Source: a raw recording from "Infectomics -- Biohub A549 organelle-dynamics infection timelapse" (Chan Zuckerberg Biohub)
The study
Live A549 human lung adenocarcinoma cells carrying fluorescent reporters were imaged in 3D over time on Mantis, a correlative label-free and light-sheet fluorescence microscope, under three conditions: uninfected, dengue virus (MOI 5) and Zika virus (MOI 5). With this marker pair, 81 fields were filmed per condition, one well each.

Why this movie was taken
It is one field of the Zika well (B4), recorded as part of this systematic collection and not chosen for what it shows; it may be uneventful. Left panel: fluorescence, green = CAAX-mScarlet (plasma membrane), magenta = H2B-IFP (nucleus). Right panel: label-free phase of the same field, one plane. No channel reports which cells are infected. 11 frames, 120 min apart, from 5 h to 25 h after infection (taking the archive's 'hours post perturbation' as the first frame); virus was added before filming. 0.260 µm per pixel. Fluorescence is a projection that may not span the cells' whole depth, shown with gamma 0.7 and fixed contrast; the brightest parts can saturate. Bleaching, drift and focus are uncorrected. Fields of one well can overlap, so they are not independent replicates.

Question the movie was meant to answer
What, if anything, changes in the shape, membrane, nuclei and number of cells between 5 h and 25 h after Zika virus is added?

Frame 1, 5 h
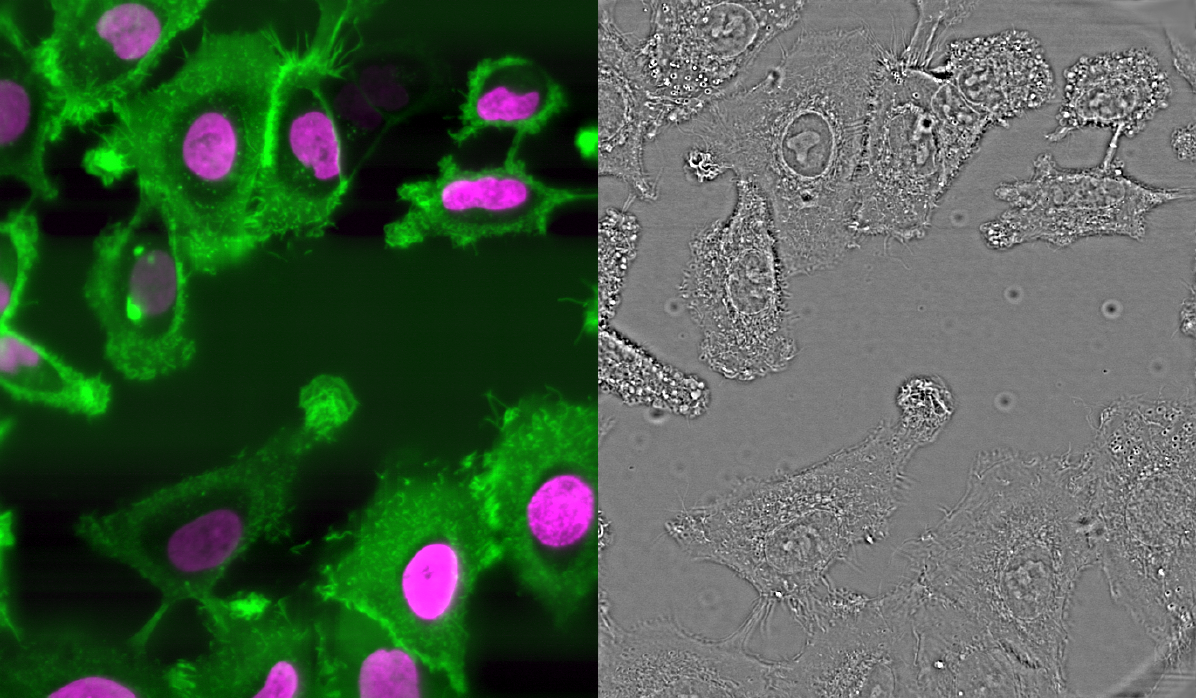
These are A549 lung epithelial cells, which normally spread on the substrate, crawl, form contacts and divide. Their prenylated CAAX-mScarlet marks the plasma membrane and its folds, and H2B-IFP marks chromatin. Zika virus is known to enter by endocytosis, fuse in acidified endosomes and copy its RNA in remodelled ER membranes, so neither reporter sees replication directly. The experiment asks whether infection eventually reshapes, rounds or kills cells. At 5 h, cells that took up virus are probably still in early translation and replication, and which ones did is unknown.

The population looks attached and active. Broad, thin cells carry short microvillus-like projections and edge filopodia, and two neighbours share a membrane-rich contact. One cell extends a long process into open substrate, ending in a folded, ruffled tip, probably an exploring protrusion, though a retracting end could look similar. Most nuclei are in interphase, with smooth or lobed outlines and visible nucleoli. The large round nucleus at the lower right edge is the exception: its chromatin is coarsely clumped and its nucleoli have faded, so this still-spread cell is probably entering prophase. No nucleus is fragmented. H2B level varies widely between cells, most simply through uneven reporter expression.

Some cells are already compact and granular in phase, two of them joined by a thin bridge, perhaps sisters. Another has bright CAAX deposits beside its nucleus, possibly endosomal or Golgi membrane. Without an earlier frame, none of this can be assigned to Zika.

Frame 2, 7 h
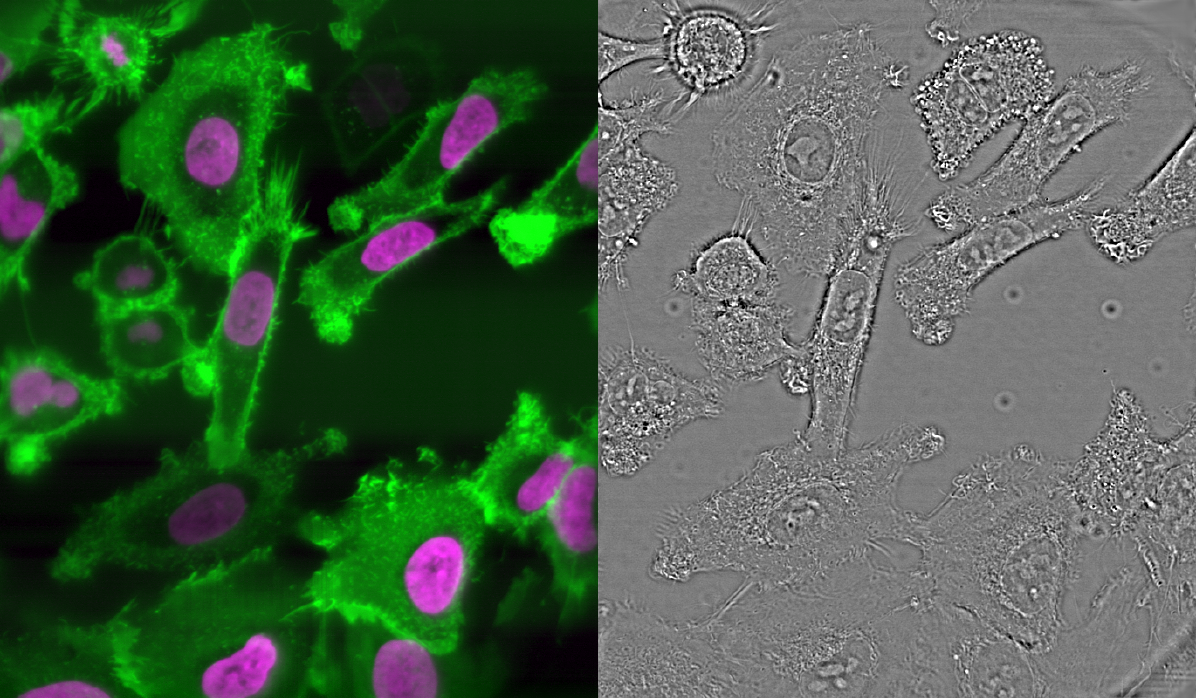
The population is cycling and crawling, with no visible cell death. Two divisions have apparently finished since 5 h. The dim-H2B cell with bright CAAX deposits is replaced by two small cells, pressed together and each with a small, dim nucleus, as expected for daughters re-forming nuclei. At the lower right edge, two smaller interphase nuclei separated by a CAAX border now occupy the place of the single large nucleus with clumped chromatin, and together they hold about as much H2B as it did once general fading is allowed for, as expected for sisters. Near the upper left edge, another cell has rounded up for mitosis, its chromatin condensed into a compact plate-like mass and its membrane tethered by retraction fibres.

One partner has left the membrane-rich contact, which has come apart. It is probably the narrow, elongated cell now reaching the neighbour below, and the spiky fibres at its upper end are probably retraction fibres from migration. The two compact cells have lost their bridge and spread into elongated shapes, so their earlier compactness was reversible, consistent with post-mitotic sisters.

The long process has shortened and its ruffled tip has shrunk, so that protrusion was transient or already retracting. These are ordinary A549 behaviours, and none points to Zika.

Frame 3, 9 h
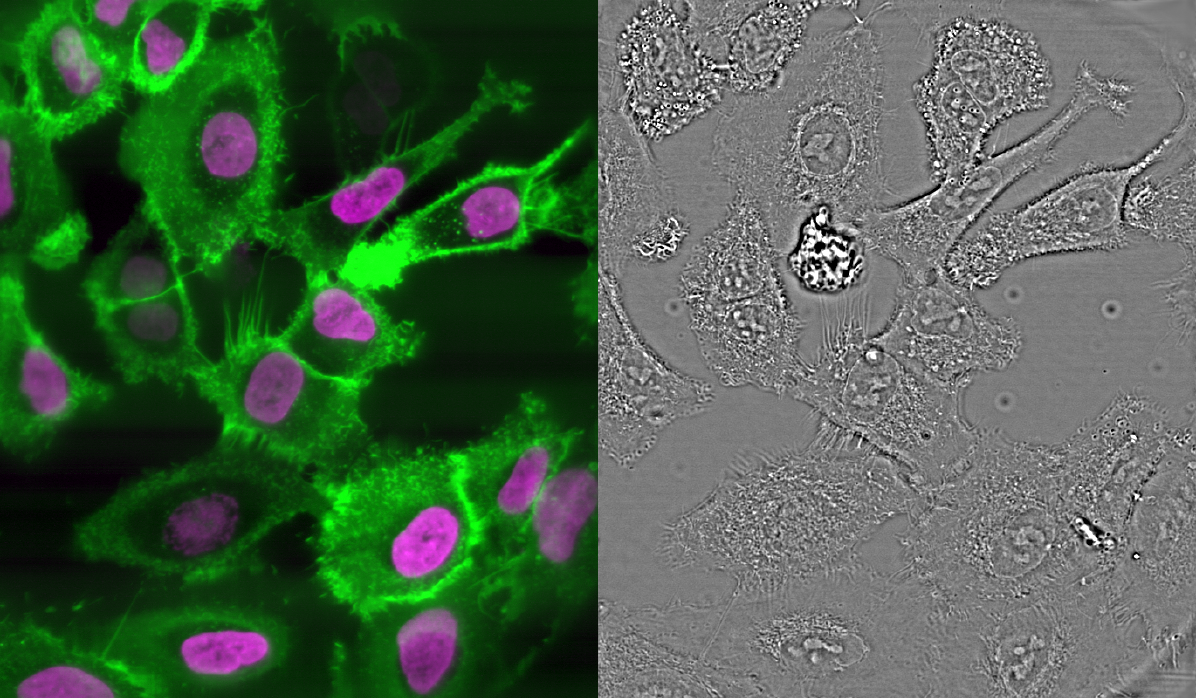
The population is still proliferating and migrating. The upper-left mitotic cell has apparently completed division: two compact, granular cells with decondensed chromatin now lie there. The dim-H2B daughters have spread into flat sisters joined by a straight membrane contact, which supports the earlier division reading. The broad, dim-H2B cell at lower left is next: its chromatin has clumped and its nucleoli have disappeared in phase, as in prophase, while the cell is still spread.

The three elongated cells at upper right have moved the same way, toward the field's centre, each by more than a nuclear length. One leads with a dense CAAX-rich ruffle and trails a thin tail. CAAX puncta between its ruffle and nucleus are probably endosomes or macropinosomes taking in membrane. Another has joined the formerly narrow cell, which has pulled in its upper end, leaving retraction fibres, and broadened.

A refractile, granular body beside the large upper cell carries only faint H2B and little CAAX. It is probably a dead cell that floated in, as no attached cell there was seen dying, so it cannot be tied to Zika. The attached cells show no clear cytopathic change.

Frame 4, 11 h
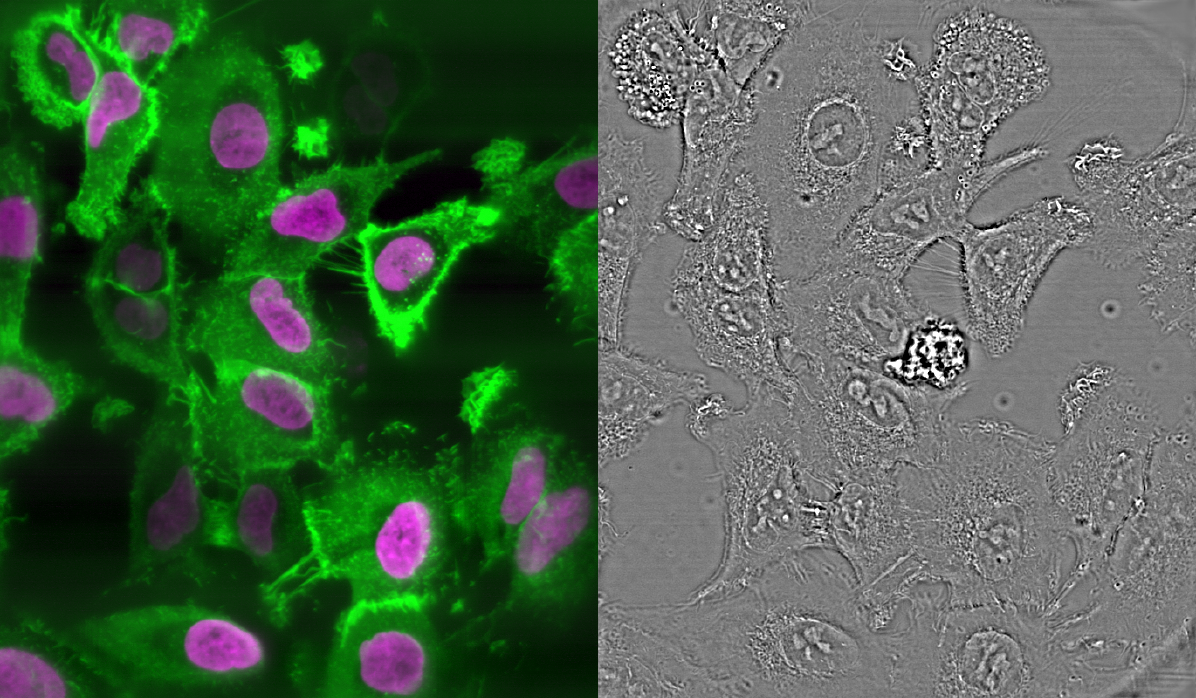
The cells are still proliferating and migrating six hours into the recording. The broad lower-left cell with dim H2B, which was condensing its chromatin at 9 h, has apparently divided: two smaller cells with dim interphase nuclei now occupy its place, joined by a CAAX-rich contact. Whether this lineage is infected is unknown, but mitosis there went through to separate nuclei.

The cell that led with the dense ruffle has moved on and changed direction. It has shortened its tail and become triangular, its membrane-rich tip now points down, and retraction fibres tie it to its neighbour. CAAX puncta remain clustered at its nucleus, as expected if ruffling keeps feeding endosomes. That neighbour has advanced and shortened its long rear process without yet giving it up. At upper left, one cell of the cluster has elongated downward while another stays compact and granular.

The refractile body has shifted by more than its own width, which supports loose debris. Separate CAAX-rich patches beside the large upper cell may be ruffles or shed fragments. No attached cell shows fragmented chromatin.

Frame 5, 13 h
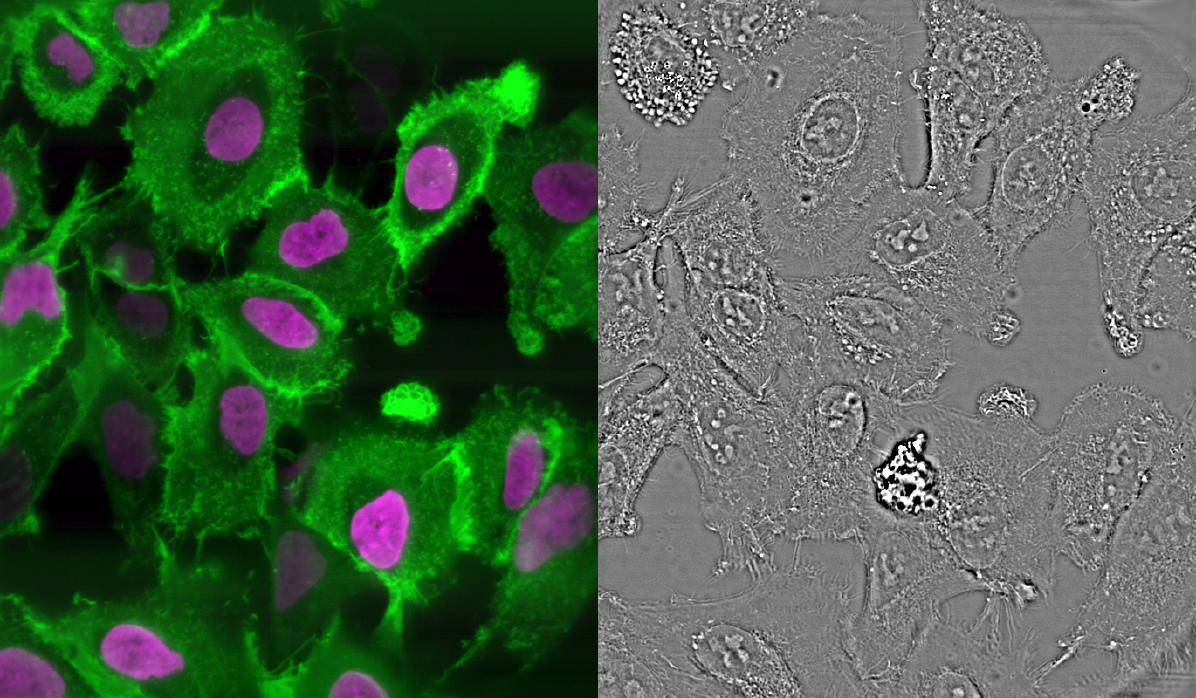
The cells are reorganising through migration, and none visibly divides or dies. The ruffling cell has reversed direction: it pulled in its downward tip, moved more than a nuclear length back up and now carries its densest CAAX ruffle at the opposite end. The tip called leading at 11 h was therefore transient or already retracting. Such a switch probably reflects Rac-driven actin assembly shifting to another edge. Its lobed-nucleus neighbour has withdrawn a long process and broadened, but short fibres still link the two.

The lower-left sisters have apparently lost their CAAX-rich contact and crawled apart, with another cell now spread between them. The patches beside the large upper cell are gone, while similar folded patches cap the edges of other attached cells, favouring short-lived ruffles over shed fragments.

Zika is known to produce progeny around this stage and to vacuolate some cells, but no clear large vacuoles, nuclear fragmentation or widespread rounding appear. The upper-left compact cell remains granular, its cause unknown.

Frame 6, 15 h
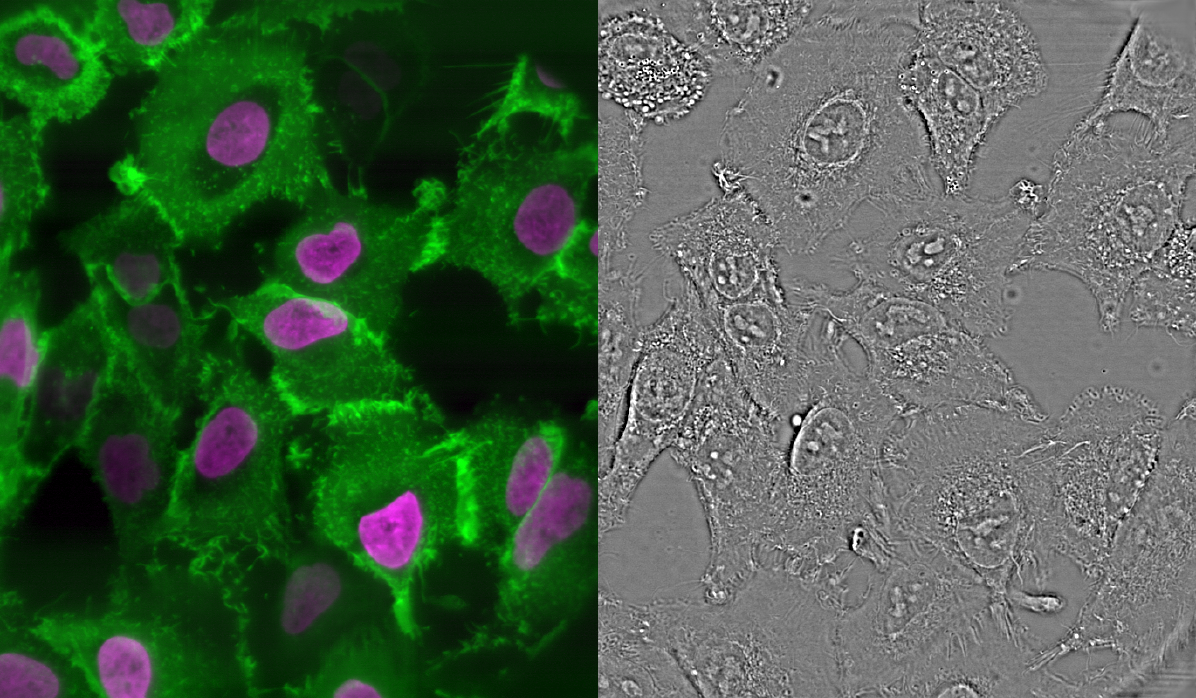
The cells are still crawling, and the interval is dominated by one departure and the refilling of its space. The ruffling cell has left its place. It is probably the cell now at the upper right edge, with straight retraction fibres along its flank. This fits movement toward its dense ruffle at 13 h, though the cut-off nucleus makes the match uncertain.

The large cell to its right and the lobed-nucleus cell have spread into the gap and now meet at a CAAX-rich border, probably overlapping, folded membrane. The elongated-nucleus cell below has extended a broad lamella downward to a similar border with its neighbour. These fresh contacts suggest that adhesion and actin-driven spreading remain intact.

The refractile body is gone, further supporting loose debris. The upper-left compact cell remains granular but attached, with an indented, unfragmented nucleus. No cell is visibly in mitosis, and no attached cell clearly dies, so at 15 h there is still no recognisable cytopathic effect. Early or non-cytopathic infection cannot be excluded.

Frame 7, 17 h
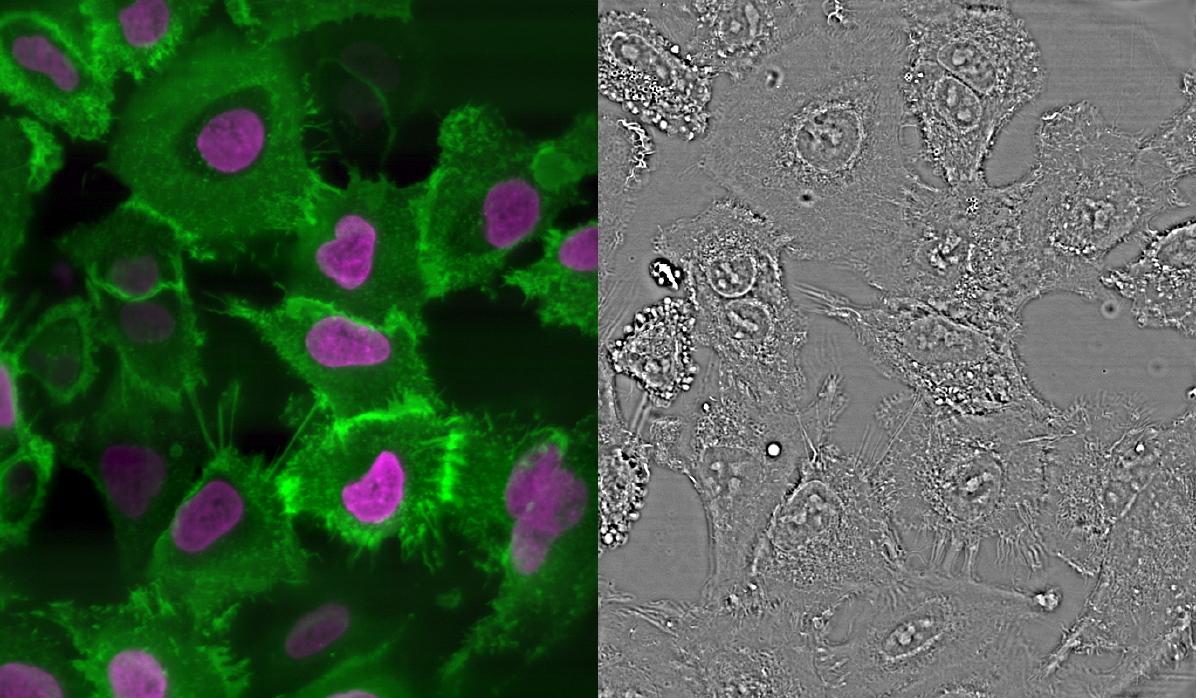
The population splits in behaviour here: most cells keep crawling, but a few at the left edge contract. The dim-H2B cell that was elongated there has apparently pulled in to a small, compact body, its rim crowded with refractile beads that could be blebs or vacuoles. A similarly granular, dim-H2B cell lies below it, possibly newly arrived from outside the field. Neither nucleus looks condensed or fragmented, so mitotic rounding or late apoptosis is unlikely. Early cytopathic change is possible, but stress or reversible rounding, as seen earlier, would look alike. A dense body with faint H2B beside them is probably a dead cell or fragment of unknown origin.

In the centre, the cell below the dim sisters has crawled away, leaving long retraction fibres still anchored toward its neighbours. The bright-H2B cell beside it has withdrawn its tail and rounded its outline while keeping CAAX-rich borders. The two nuclei at right now overlap in projection, so their uneven outline is not evidence of fragmentation.

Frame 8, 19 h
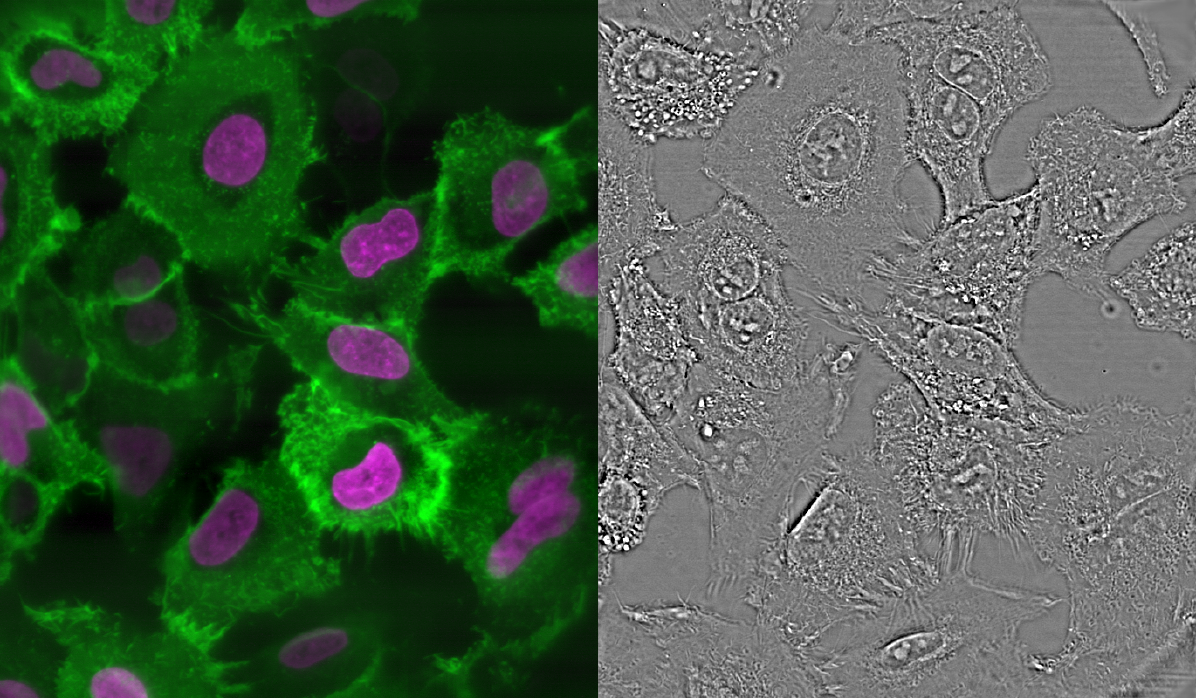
The contracted dim-H2B cell at the left edge has respread: its beaded rim is gone, and it now lies flat, sharing a thin CAAX border with the dim sisters. Its rounding at 17 h was therefore reversible, which weakens the cytopathic reading, though not the possibility that it is infected. The similar cell below remains compact and beaded with an unfragmented nucleus, now beside a brighter-H2B cell that has moved in from the edge. The granular upper-left cell also stays attached.

In the centre, the lobed-nucleus cell has pulled away from the large upper cell, narrowing and trailing parallel retraction fibres as its nucleus elongates, probably under traction. The cell that crawled off has lost its long fibres; a faint CAAX-bearing strip nearby may be membrane left behind. The bright-H2B cell has exchanged its sharp side ruffles for a broad, folded membrane sheet, suggesting continued actin remodelling.

No attached cell is visibly dividing or dying.

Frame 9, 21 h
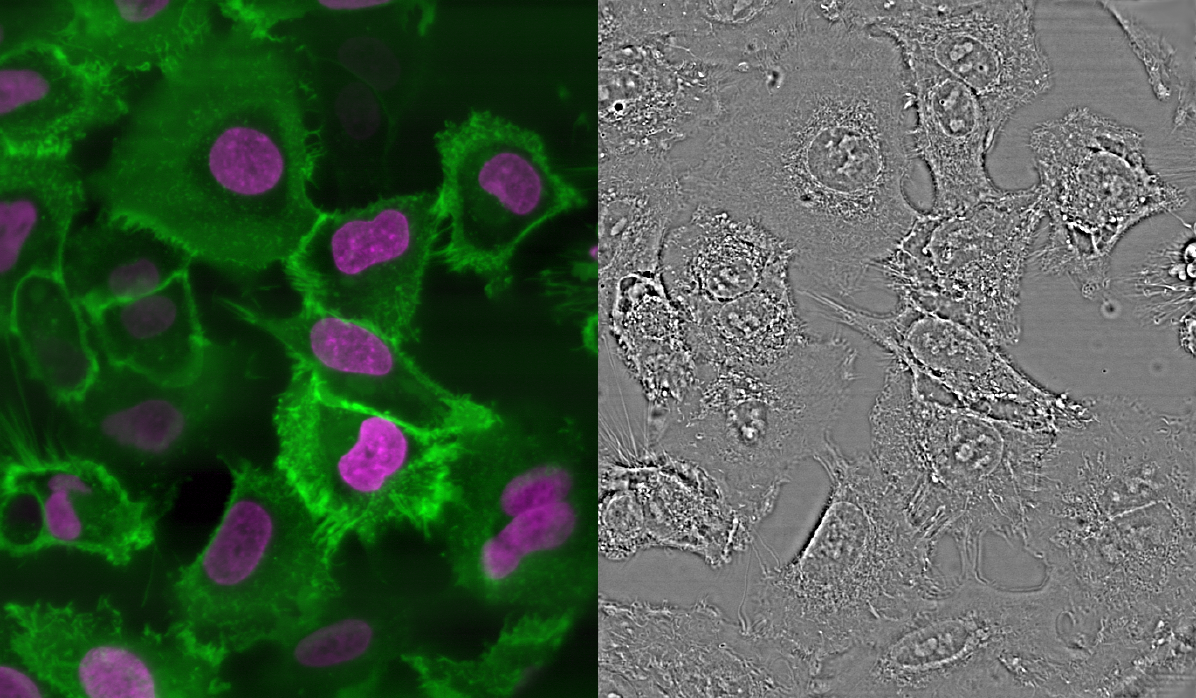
Contraction and respreading continue, and the cells that looked abnormal are not following a one-way path toward death. The upper-left granular cell has lost most of its beaded rim, flattened and shifted toward the left edge, so its long-lasting granularity was also largely reversible. The dim-H2B cell beside the dim sisters, respread at 19 h, has contracted again into a narrow, dense body with a sharp CAAX rim. A newer change is internal: in this cell, the upper-right cell and the central elongated-nucleus cell, sharp phase boundaries now run around part of the nuclear region. They could mark swollen or reorganised cytoplasm, or simply a thicker cell body.

Below the contracted cell, the brighter-H2B cell has crawled downward, trailing long retraction fibres, and now borders or wraps around the compact dim-H2B cell. Its nucleus is deeply constricted into two unequal lobes, probably squeezed by migration and crowding; early fragmentation cannot be excluded. The apparent enclosure could be cell-in-cell, but overlap in projection is simpler.

At the right edge, a spread cell has retracted largely out of view, and its visible margin bears large, round, bleb-like beads and retraction fibres. This could be mitotic rounding, stress or early death, whether or not Zika is involved. The lobed-nucleus cell has regained contact with the large upper cell.

